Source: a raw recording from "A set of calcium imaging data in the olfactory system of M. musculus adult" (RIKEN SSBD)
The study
The authors use in vivo two-photon GCaMP imaging at several levels of the adult mouse olfactory system (sensory neuron cell bodies, their axon terminals in glomeruli, mitral/tufted cell dendrites and cell bodies) to compare activity during nasal airflow and during odors.

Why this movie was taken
It is one of many recordings, a trial (number 4, field anterior1) in a series testing nasal airflow at rates such as 100, 200 and 300. Here the rate is 200 (probably mL/min). The field shows mitral/tufted cell dendrites in olfactory bulb glomeruli, 509 x 509 µm, 1.99 µm per pixel. The GCaMP variant and exact genotype are not recorded. Left: fluorescence in gray, fixed contrast. Right: the same field as dF/F against the mean of 0-9 s; black no change, red to yellow to white increasing, blue to cyan decreasing. There are 104 frames, 0.429 s apart, covering 0.0-44.2 s of a 45 s recording. Airflow times are not recorded; an onset near 13 s is only inferred from sampled trials, and the end is unknown. Frames are a 3-frame running mean, without motion or bleaching correction, and too slow to resolve sniffs; fast flicker may be aliasing. The trial was not chosen for its content and may be uneventful.

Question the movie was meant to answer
Does calcium in mitral/tufted dendrites change during nasal airflow at this rate, and if so where, when and in which direction?

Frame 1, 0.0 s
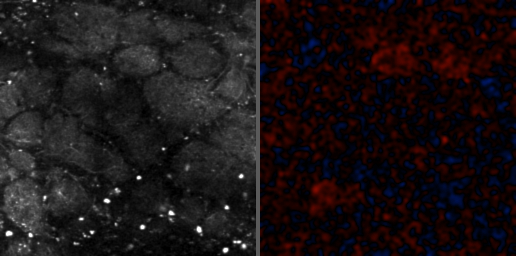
Mitral and tufted cells, the output neurons of the olfactory bulb, branch here into dense apical tufts, and each tuft bundle fills one glomerulus. The tufts appear as rounded, finely textured GCaMP territories, from about 50 µm across in the smallest to about 170 µm in the largest. The dark seams between them probably hold unlabelled juxtaglomerular cells, while a few thin fibres at their edges are probably dendritic shafts. From other work, each glomerulus collects axons from sensory neurons expressing one odorant receptor. Their glutamate depolarises the tufts, calcium enters and GCaMP brightens, while local interneurons can hold the tufts down. Sensory neurons differ in their response to mechanical force, and airflow without added odor drives their axons in about half of all glomeruli (PMC13116878), so airflow may excite some tufts and, through inhibition, quiet others. The trial tests this at rate 200.

The network is now in its baseline period, before the inferred airflow onset. Calcium is close to its own average across most of the field, but not uniform: an oval glomerulus below the large upper pair, the dim round one beside it and, on the far side of the field, one with a star of fibres sit about 6-7% above their baseline means, and a small fibre-edged glomerulus sits slightly below. Because the excess fills glomerular outlines, it probably reflects spontaneous or breathing-linked input to those tufts, though slow drift or bleaching could contribute. The fine mottling elsewhere is noise-level.

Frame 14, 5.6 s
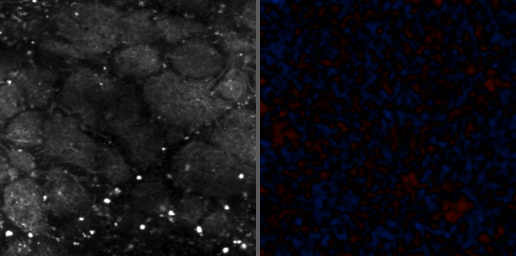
The tufts are still in their resting state, with small fluctuations that differ between glomeruli. The calcium excess in the oval glomerulus and its dim round neighbour fades over about 2 s, and the oval one dips just below its mean near 4 s. The star-fibred glomerulus, across the field, loses its excess within about 1 s and is now marginally low. Decay over a second or two fits clearance of calcium and slow GCaMP unbinding after a brief spontaneous or breathing-linked input. The faint field-wide excess disappeared within the first second, so early bleaching or a focus shift probably contributed, but neither easily explains the glomerulus-shaped part.

Other tufts move the opposite way: the small fibre-edged glomerulus goes from slightly low to slightly high by 2.6 s, and a small dim glomerulus at the lower edge of the field, low earlier, is now weakly raised. These opposing drifts probably reflect separate sensory inputs and local inhibition, but they barely exceed noise. They set the level an airflow response must exceed.

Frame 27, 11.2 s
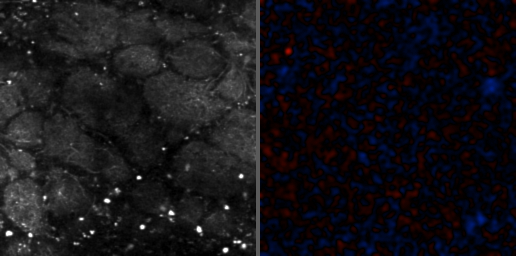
The tufts remain in spontaneous activity before the inferred airflow onset, and individual glomeruli rise and fall at different times. The clearest rise is in the small round glomerulus beside the striped one: its calcium climbs by 9.4 s, peaks about 12% above its mean near 10.3 s and has almost returned by 11.2 s. A thick process leading into it brightens at the same time. The shape and brief course suggest a burst of activity, perhaps breathing-linked sensory input, spreading through one set of tufts and probably into its dendritic trunk.

The oval glomerulus dips briefly at 6.0-6.4 s, then recovers. The small fibre-edged glomerulus, slightly high at 5.6 s, is clearly below its mean at 11.2 s, and so is a small glomerulus in the lower corner, a neighbour of the one that was weakly raised at 5.6 s. Less sensory drive or more local inhibition could lower their calcium, and these data cannot separate the two. The weak rise across the upper field near 8.6 s ignores glomerular borders, so a focus shift is likelier; a single brightening punctum may also reflect movement. Resting swings are therefore larger than the earlier interval suggested.

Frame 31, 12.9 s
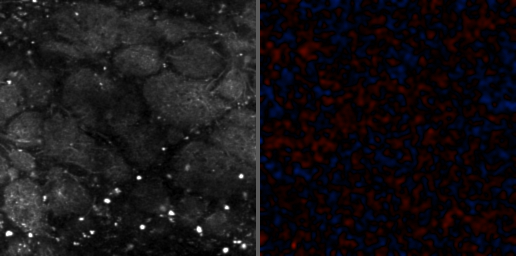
The tufts are recovering from their resting dips, and none yet shows a clear airflow response as the inferred onset approaches. In the small fibre-edged glomerulus, calcium is lowest at about 11.6 s, then climbs back. By 12.9 s only a faint, ragged deficit remains in it and the tissue beside it. The small glomerulus in the lower corner recovers on a similar schedule, low until 12.0 s and near or marginally above its mean by 12.9 s. Recovery within about 1-2 s fits a brief loss of sensory drive or a passing episode of inhibition better than bleaching, which would not reverse. A small bright spot bordering the fibre-edged glomerulus at 11.6-12.0 s hints that slight movement adds to its dip.

A weak rise at 12.0-12.4 s lies in the dim territory beside the large upper glomerulus rather than in that glomerulus itself, which stays at its mean. The slight, scattered excess across the middle of the field follows no glomerular outline, so it is probably noise or a small focus shift.

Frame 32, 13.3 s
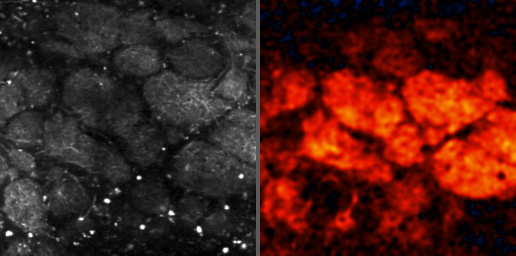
Many tufts are now driven at once, abruptly, near the inferred airflow onset. Calcium rises within about one frame in the large fibre-rich glomerulus, the small fibre-edged one, the adjoining large glomeruli across the dark seam, and several dim central ones, by about 30-40%. The compact bright glomerulus rises less. Near-synchronous recruitment fits sensory neurons excited together by airflow, probably mechanically, with glutamate depolarising the tufts; trace odor or arousal could contribute. The running mean blurs the onset and dilutes the first step.

The response is selective: the striped glomerulus and the star-fibred one beside the compact bright glomerulus stay near baseline although tufts around them respond, so their input is probably weaker or inhibition offsets it. The tufts nearest the top also look quiet, but the scan had passed most of them before the response began, so nothing can yet be said about their input. The seams and stable bright puncta remain dark in dF/F, arguing against movement or a light change. A thin curved process ending in a small ring also brightens, probably a tufted or juxtaglomerular cell with its dendrite. No glomerulus is clearly suppressed yet.

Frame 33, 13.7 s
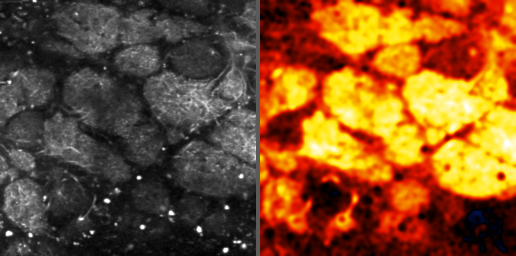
Airflow-timed excitation is now spreading through the tufts and deepening. Calcium climbs steeply in every glomerulus that had started to respond, most in the fibre-rich one and the large pair across the seam. The large upper glomerulus and the small oval one below it, barely raised at 13.3 s, have now joined. Their lag may be only the raster scan passing the top before onset, so it need not mean slower input; the running mean also stretches the rise.

Thin processes running from the fibre-edged glomerulus around the dim round one brighten too. These are probably mitral or tufted dendrites in which spikes carry calcium beyond the tuft.

Selectivity holds: the dim round and striped glomeruli rise only weakly, perhaps from out-of-focus neighbours, and the one beside the compact bright glomerulus stays at baseline or just below, despite active surroundings. Weak sensory input or lateral inhibition could explain this. A faint deficit in the lower corner is too small to call suppression.

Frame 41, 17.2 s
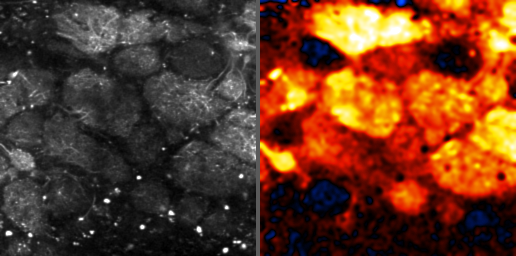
The tufts pass their first excitatory peak and then diverge into sustained, transient and suppressed responses. Calcium peaks around 14.2-15.0 s in most active glomeruli. The compact bright one has lost about three quarters of its excess by 15.4 s and is at baseline by 17.2 s, and the lower central ones fall to about a quarter of their peaks by 16.7 s, while the large upper pair stays strongly raised. Because indicator decay alone should not differ this much between neighbours, receptor adaptation, waning transmitter release and local inhibition probably differ among glomeruli; whether airflow has ended is unknown.

The small round glomerulus below the striped one starts with the others but climbs more slowly and peaks last, near 15.4 s, together with its probable dendritic trunk, and stays high.

Suppression is now convincing, though shallow. The star-fibred glomerulus beside the compact bright one drops below baseline by 15.0 s and settles about 5% low; a dim territory beside the large upper glomerulus follows by 15.9 s, and the small lower-corner glomerulus is also a few percent low. Periglomerular or short-axon inhibition could do this, but so could reduced glutamate input, which accounts for most mitral/tufted suppression during odors (PMC8059884). The dim round glomerulus near the top rises by about half, then returns to baseline as its neighbours fade, so out-of-focus light probably contributes.

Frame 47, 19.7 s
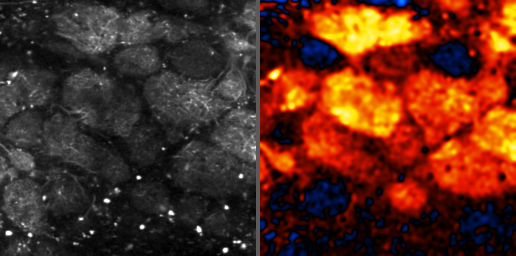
Excitation is waning, but in humps rather than smoothly, while suppression persists in some tufts. The central glomerulus sinks until about 17.6 s, regains some calcium by 18.4-18.9 s and then fades. The fibre-rich glomerulus, the dimmer one below the central glomerulus and the late-peaking round one show the same hump, and the upper pair shows a smaller one about a second earlier. The crest follows the order in which the scan reaches the tufts, so it is probably a faster rhythm seen through the slow scan: the tufts may be driven in pulses, by breathing or by pulsed airflow, on a falling mean. Adaptation or waning transmitter release could lower that mean. The late-peaking glomerulus drops fastest, after about 18.9 s, and the oval one falls to about 15% above baseline.

The dim round glomerulus near the top moves from near baseline to a deficit across most of its tuft, although fading light from its neighbours probably exposes some of it. The territory beside the large upper glomerulus and the star-fibred one also stay below baseline. Bleaching alone would not single these out. The small lower-corner glomerulus returns almost to its mean near 18 s, then sinks about 6% below it by 19.7 s, so its weak suppression fluctuates rather than disappears.

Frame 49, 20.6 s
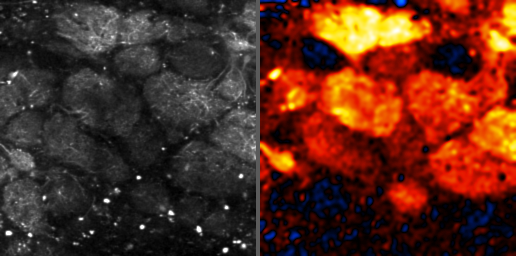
The tufts are lifted again at slightly different moments, which fits continued pulsed drive rather than a simple common end of airflow. The small late-peaking round glomerulus rebounds and its thick trunk brightens with it, so renewed activity in that tuft probably spreads into the dendrite. The large upper pair also climbs, and the small glomerulus among the bright puncta rises slightly, while the larger of the pair across the seam nearly holds its level. Meanwhile the large central glomerulus falls from about 60% to about 50% above baseline and then levels off, and the dimmer ones below it reach a low point. This order again follows the scan, so an undersampled fast rhythm could produce it; opposite trends at one moment need not mean that neighbouring tufts receive opposing inputs. Bleaching or a focus shift would not reverse in this way.

Suppression also loosens: the deficits in the dim round glomerulus, the territory beside the large upper one and the star-fibred glomerulus become shallower or patchier. All remain slightly below baseline, so this is partial relief at most, and light from the brighter upper pair may contribute nearby.

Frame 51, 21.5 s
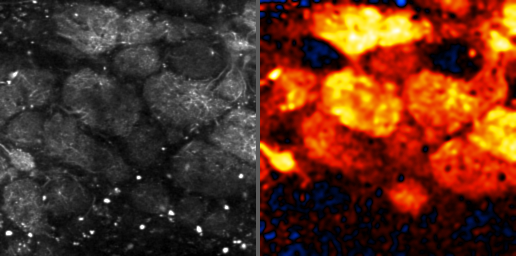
The tufts crest again, about 3 s after the previous hump. The large central glomerulus and the dimmer one below it, both low at 20.6 s, climb through 21.5 s, while the fibre-rich glomerulus, the smaller of the pair across the seam and the late-peaking round glomerulus with its trunk also rise. The upper pair has just passed its crest. A rhythm of about 2 Hz, sampled at 2.3 frames per second, would appear as just such a slow beat, arriving later in tufts scanned later, even from one edge of a glomerulus to the other. The tufts are therefore probably still being driven about twice a second, by breathing, which runs at 2-4 Hz in anesthetized rodents (PMC7378796), or by rhythmically delivered airflow, rather than by a separate slow wave of input.

The central glomerulus brightens throughout but most in its upper part, lower edge and side lobe, so its dendrites probably receive unequal input or lie at different depths.

The territory beside the large upper glomerulus stays below baseline, the dim round one is only patchily and marginally low, and the star-fibred glomerulus keeps a patchy deficit. The drive thus remains selective.

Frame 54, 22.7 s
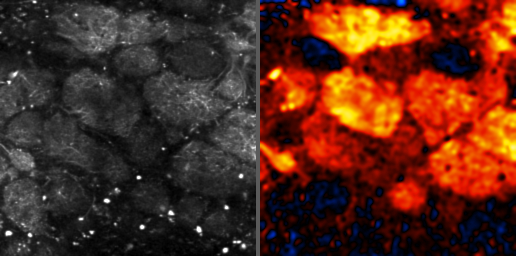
The apparent wave passes its crest in most tufts, but their excess persists, so sensory drive probably continues about 9 s after it began. The late-peaking round glomerulus falls fastest, by about a third, and its trunk dims with it. The fibre-rich glomerulus, the upper pair and the dimmer territories below the central one decline more gradually, while the oval glomerulus sinks toward baseline. The central glomerulus crests at about 21.9-22.3 s before fading, with its lower edge still strongest; this stable pattern fits unequal input or dendrite depth within it.

The larger glomerulus of the pair across the seam crests last, gaining calcium to about 22.3-22.7 s, when its smaller partner has already lost about a quarter of its excess. A uniform light or focus change would not split them, but the scan reaches most of the larger one later, so the same undersampled rhythm can, without separate inputs or inhibition.

The three suppressed territories remain at or below baseline, although the dim round glomerulus is only slightly low. The deficit in the star-fibred glomerulus looks slightly more coherent, favouring continuing suppression, though weaker out-of-focus light could help expose it.

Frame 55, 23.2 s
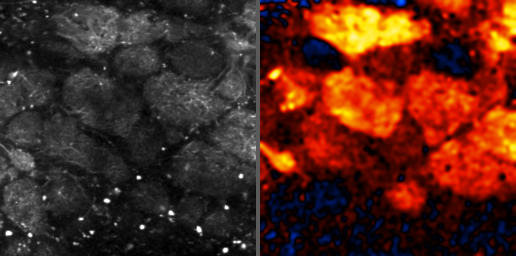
The tufts in the middle of the field keep losing calcium, and the larger glomerulus across the seam, which had just crested, now joins the decline. It and its smaller partner dim together. The central glomerulus falls most clearly, across its whole tuft but with its lower edge still strongest, and the dim territories below it fade further. The central glomerulus is now lower than in the dips between earlier crests, so sensory drive may really be waning, with indicator decay following. Bleaching is unlikely, because the large upper pair gains slightly over the same interval. That gain fits its earlier place in the same undersampled rhythm, so it need not mean separate or longer-lasting input.

The late-peaking round glomerulus and its trunk have almost stopped falling. Suppression probably continues: the deficit beside the large upper glomerulus remains solid, and the one in the star-fibred glomerulus broadens slightly, although dimming neighbours may expose it. These one-frame shifts are small, and no common abrupt fall yet marks the end of airflow.

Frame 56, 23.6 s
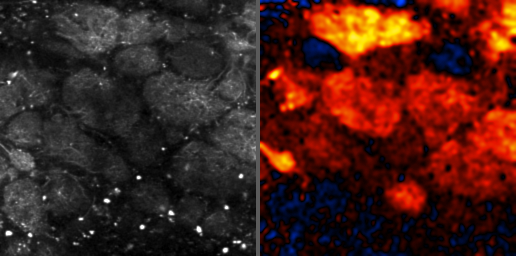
The tufts across the middle of the field lose calcium together and faster than in the previous interval, so their excitation is now clearly collapsing. The central glomerulus, the fibre-rich one and the pair across the seam all lose about a third of their excess within one frame. The larger of that pair loses the largest share, while its smaller partner keeps a stronger core. This near-synchrony fits a common loss of sensory drive followed by calcium clearance and slow GCaMP unbinding. Because calcium falls well below the dips between earlier crests, the end of airflow is becoming likelier than another trough in the rhythm.

The loss is not global: the large upper pair dims by less than a fifth, and the late-peaking round glomerulus, its trunk and the small glomerulus among the bright puncta hold nearly steady. That argues against bleaching or a field-wide focus shift. The upper pair may only be at an earlier phase of the rhythm, whereas the glomerulus among the puncta probably has longer-lasting input or less local inhibition. The three suppressed territories stay below baseline, so their suppression has not lifted with the fading excitation around them.

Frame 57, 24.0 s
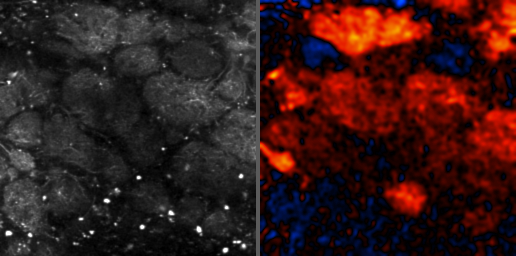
Excitation is now collapsing across most of the active tufts, and the loss reaches some that had resisted it. The central glomerulus drops to a weak, patchy excess, losing its strong lower edge, and the larger glomerulus across the seam is close to baseline. The fibre-rich glomerulus keeps mainly a small patch among its fibres, while the smaller partner across the seam retains a dimmer core. The large upper pair also falls clearly, and the late-peaking round glomerulus weakens with its trunk, so the independence I gave these tufts at 23.6 s was partly a delay. Such a broad decline about 10 s after the response began makes the end of airflow more plausible.

As this excitation fails, other tufts begin to turn upward: calcium starts to rise in the striped glomerulus, and the small lower-corner glomerulus crosses from its deficit to a weak excess. The small glomerulus among the bright puncta barely changes, so a global light or focus change is unlikely. The compact bright glomerulus, excited only briefly at onset, is now about 5% below baseline. Suppression or low input persists in the three suppressed territories, deepening beside the large upper glomerulus, where lost out-of-focus light may expose it.

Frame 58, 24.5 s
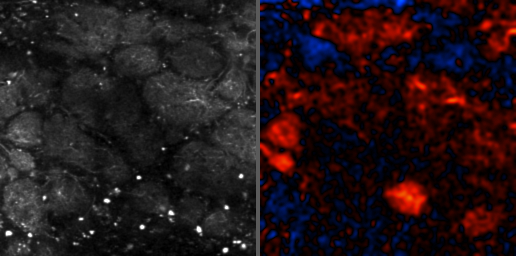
Excitatory drive now drops out of the large upper pair as well, whose calcium falls from among the strongest in the field to a weak, ragged excess within about one frame. The central glomerulus is nearly back to baseline, and the fibre-rich one keeps only sharp remnants along its fibres, where slight movement may contribute. This steep loss, spread across differently tuned tufts, favours the end of airflow, although a pause in breathing-linked input could look similar.

A second group of tufts does the opposite. The striped glomerulus, little changed since its small transient at onset, gains calcium across its outline, the small lower-corner glomerulus that was weakly suppressed also rises, and the one among the bright puncta strengthens slightly. The star-fibred glomerulus climbs from its deficit to just above baseline. Because two of these were suppressed during the excitation, they look like off-responses, with release from inhibition or delayed input as possible causes. The late-peaking round glomerulus dims by about a third.

Deficits broaden in the dim round glomerulus and beside the large upper one, persist in the compact bright one, and appear as fragments at the edge of the oval one. Inhibition or reduced input probably outlasts excitation there, but lost out-of-focus light may expose it.

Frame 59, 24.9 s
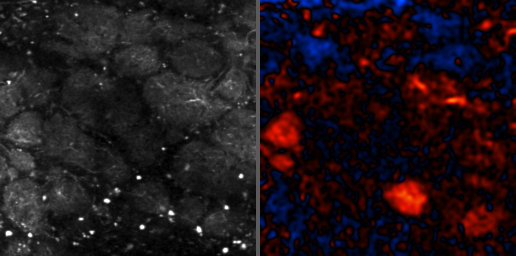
The tufts first excited by airflow have now almost emptied of their excess calcium, while the delayed group stays driven, so the network has switched from one set of active glomeruli to another. The large upper pair, still raised at 24.5 s, falls to scattered traces, and the central territories sit near baseline with faint, noise-level dips. The fibre-rich glomerulus keeps sharp streaks along its bright fibres, which may be residual dendritic calcium or slight movement.

Within the delayed group, the striped glomerulus holds its new level and fills its outline, the one among the bright puncta stays strongest, and the small lower-corner one gains slightly. The star-fibred glomerulus stays a few percent above baseline after its earlier deficit. Their persistence strengthens the off-response reading, probably through release from inhibition or delayed input. The late-peaking round glomerulus instead shrinks and dims beside the raised striped one, so the two follow separate inputs.

The deficits in the dim round glomerulus and beside the large upper one persist, and the compact bright glomerulus and a small one at the end of the upper pair, both excited at onset, are also below baseline. Inhibition, reduced input or a slow after-effect of strong firing could hold them down.

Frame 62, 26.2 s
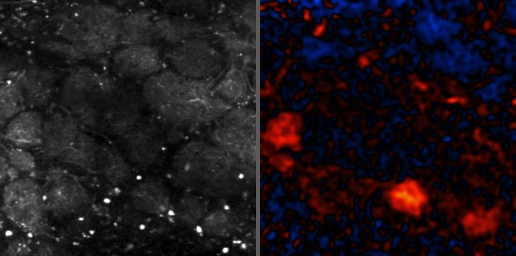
The network has settled into its second pattern. The first-driven tufts finish losing calcium while the delayed group holds. The fibre-rich glomerulus loses most of its diffuse excess, and its bright streaks fade in place to about half over 1 s. This fits slow calcium clearance and GCaMP unbinding in individual dendrites better than the slight movement I had allowed for. The late-peaking round glomerulus falls almost to baseline by 25.3 s and is just starting to recover.

The glomerulus among the bright puncta stays strongest, the small lower-corner one gains slightly, and the striped one holds without climbing further. Lasting over 1 s, these are unlikely to be aliased flicker.

The previously suppressed star-fibred glomerulus now stays weakly above baseline, perhaps as rebound after inhibition lifts. In contrast, the dim round glomerulus and the territory beside the large upper one stay low. Two tufts excited at onset also sit below baseline: a small glomerulus at the end of the upper pair, about 10% low, and the small fibre-edged one, which is only now slipping under. Local inhibition, reduced resting input or an after-effect of firing could explain this, so recovery differs between glomeruli.

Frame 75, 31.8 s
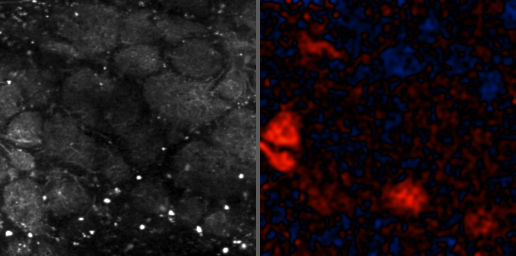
The delayed tufts remain driven, but they no longer behave as one group. The striped glomerulus keeps gaining calcium until about 28-29 s, most along its lower edge, then eases slightly, whereas the glomerulus among the bright puncta fades slowly and the small lower-corner one rises and falls twice, weakening by 31.8 s. The star-fibred glomerulus stays weakly raised. Lasting several seconds, these signals need continuing input or prolonged excitability, because indicator decay alone would not make the striped one rise.

The late-peaking round glomerulus was not simply declining: it surges with its trunk at 27.0 s, ebbs by 29.6 s and is surging again by 31.8 s. Recurrent bursts, perhaps spontaneous or breathing-linked, probably send calcium into the dendrite.

Suppression lifts unevenly. The territory beside the large upper glomerulus returns to baseline by about 27 s and then overshoots, reaching about 15% above it near 31.3 s, a rebound like that of the star-fibred glomerulus. The dim round one moves close to baseline by 30 s. The small fibre-edged one dips further near 28 s, almost recovers by 30.9 s and slips again. The oval glomerulus falls below baseline only from about 31.3 s.

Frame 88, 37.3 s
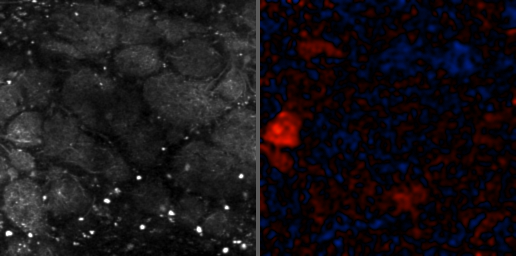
The delayed activity is breaking into separate, fading bursts, so the network is drifting toward rest without settling evenly. The late-peaking round glomerulus peaks with its trunk at 32.2-32.6 s, about 44% above baseline, and loses most of its excess by 33.5 s, fitting a brief burst followed by calcium clearance; a smaller burst follows near 35 s. The striped glomerulus ebbs until about 36 s, then rises again by 37.3 s while the round one stays weak, so renewed input or excitability is probably local to it.

The glomerulus among the bright puncta declines unevenly. The small lower-corner one briefly rises at 32.2-33.0 s; a neighbouring territory joins at 33.5 s, and both fade by 35.6 s. The rebounds in the star-fibred glomerulus and in the territory beside the large upper one last through most of the interval, the first thinning after 36 s.

Other tufts dip. The oval glomerulus is about 7% low at 33.5 s and the small fibre-edged one about 12% low at 32.6 s before it recovers. The dim round one falls again, most clearly at 37.3 s, so inhibition or reduced resting input fluctuates there instead of simply lifting.

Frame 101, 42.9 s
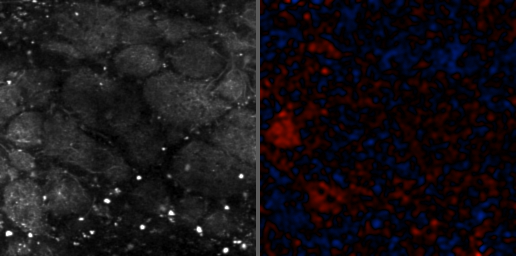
The tufts now fire in separate, local bursts with no shared wave, so the network is probably near its resting state but still unevenly excitable. The star-fibred glomerulus beside the compact bright one, suppressed during the broad excitation and weakly raised since, gains further calcium by 38.2 s, peaks about 12% above baseline near 39.1 s and fades slowly. A small spot near the star's hub changes least, perhaps because resting fluorescence there is high. The late-peaking round glomerulus, nearly quiet at 38.2 s, bursts again with its trunk, peaking near 40 s and almost gone by 42.1 s. The striped glomerulus eases by 38.6 s, before that burst peaks, partly recovers, then weakens after about 41.6 s. This staggering fits separate spontaneous or breathing-linked inputs; mutual inhibition is possible but unproven.

The deficits also move between tufts: the oval glomerulus is lowest near 39 s, then the dim round and small fibre-edged ones near 40-41 s, and all become shallower by 42.9 s. Fluctuating inhibition or sensory input explains this better than steady bleaching.

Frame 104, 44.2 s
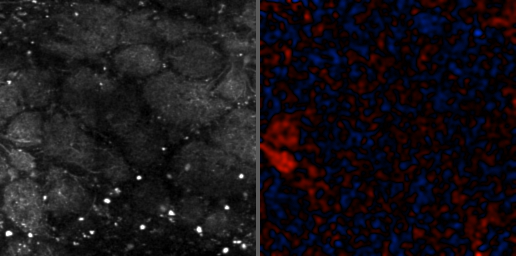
The late-peaking round glomerulus bursts again while most of the network settles toward rest. Its calcium climbs from a faint excess through 43.3 s to about 20% above baseline by 43.8 s and stays there at 44.2 s, with the trunk rising in step, so the tuft and its parent dendrite are probably excited together. Since the broad excitation ended its bursts have come at uneven intervals of roughly 3-5 s, which suits spontaneous input or intrinsic bursting better than a steady breathing rhythm, though slow sampling cannot exclude aliasing. The striped glomerulus stays raised and eases only slightly, giving little support for mutual inhibition between the two.

The star-fibred glomerulus and the territory beside the large upper one lose most of their rebound, and the dim round glomerulus's deficit dissolves into noise, consistent with its inhibition or loss of input lifting.

Over the trial, dendritic calcium therefore changed in both directions: broad excitation from about 13 s to 24 s, selective suppression within it, then longer-lasting local activity that included tufts suppressed before. Airflow is the likely trigger, because other trials on this field show the same start and collapse, but its timing was not recorded.

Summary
Mitral and tufted cells gather odorant-receptor-specific sensory input in glomerular tufts, while local interneurons can restrain them; calcium entry brightens GCaMP. From 0 to 13 s individual tufts showed only small, unsynchronised swings. At 13.3 s many glomeruli gained calcium within about a frame, and most peaked at 14.2-15.0 s. Their courses then diverged: some faded early, the large upper pair stayed high, and the small round glomerulus below the striped one climbed more slowly and peaked last with its trunk. By 15-20 s several territories had fallen about 5-10% below baseline, through inhibition or reduced input. The excess carried slow humps about 3 s apart that reached tufts in scan order, so they are probably an undersampled drive near 2 Hz. Broad excitation collapsed between 23.2 and 24.9 s. As it collapsed, the striped glomerulus, the one among the bright puncta and a small lower-corner one gained or kept calcium, and two suppressed territories later rebounded above baseline. Local bursts and shifting dips followed, and most tufts were near rest at 44.2 s, apart from the late-peaking and striped glomeruli.

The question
This movie answers the question largely but not fully. Dendritic calcium clearly changes, in both directions and by glomerulus. Frames at 13.3-13.7 s show widespread excitation, strongest in the fibre-rich glomerulus and the pair across the seam. Frames at 17.2-22.7 s show weak, selective suppression beside the large upper glomerulus and in the star-fibred one beside the compact bright one, and less securely in the dim round one. By 24.9 s excitation is nearly gone and a delayed group is raised. Glomerular outlines and opposite signs argue against bleaching or focus shift. Airflow is very probably the cause: three other trials at this rate, one at 100 and one at 300 start near 13 s and collapse near 24 s. In the upper pair the later response was weaker at 100 and stronger at 300, but single trials cannot establish rate dependence. No trial without airflow was available, and sniff timing is unresolved.

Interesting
1. The striped glomerulus responds little during broad excitation, rises from 24.0 s and is still raised at 44.2 s. The small lower-corner glomerulus goes from weakly suppressed to raised at the same time. These look like off-responses, through release from inhibition or delayed input. A striped rise after the collapse recurs in all six trials, so its link to airflow offset is likely. Record airflow, vary its duration, and image sensory terminals alongside the tufts.

2. A rhythm near 2 Hz probably drives the tufts throughout the response. The humps beat at about 0.33 Hz in all six trials, appear only during the response, and shift with scan position even within single glomeruli. Pulsed airflow or breathing could set it. Aliasing is well supported; the source is unknown. Scan faster with airflow and breathing recorded.

3. Territories that fall below baseline while neighbours are excited recover differently: the star-fibred one and the one beside the large upper glomerulus rebound, while the dim round one stays low or fluctuates. Lateral inhibition and rebound are plausible, but reduced glutamate input explains most such suppression during odors (PMC8059884), and lost out-of-focus light could contribute. Test with glutamate imaging, neuropil correction and GABA-receptor block.

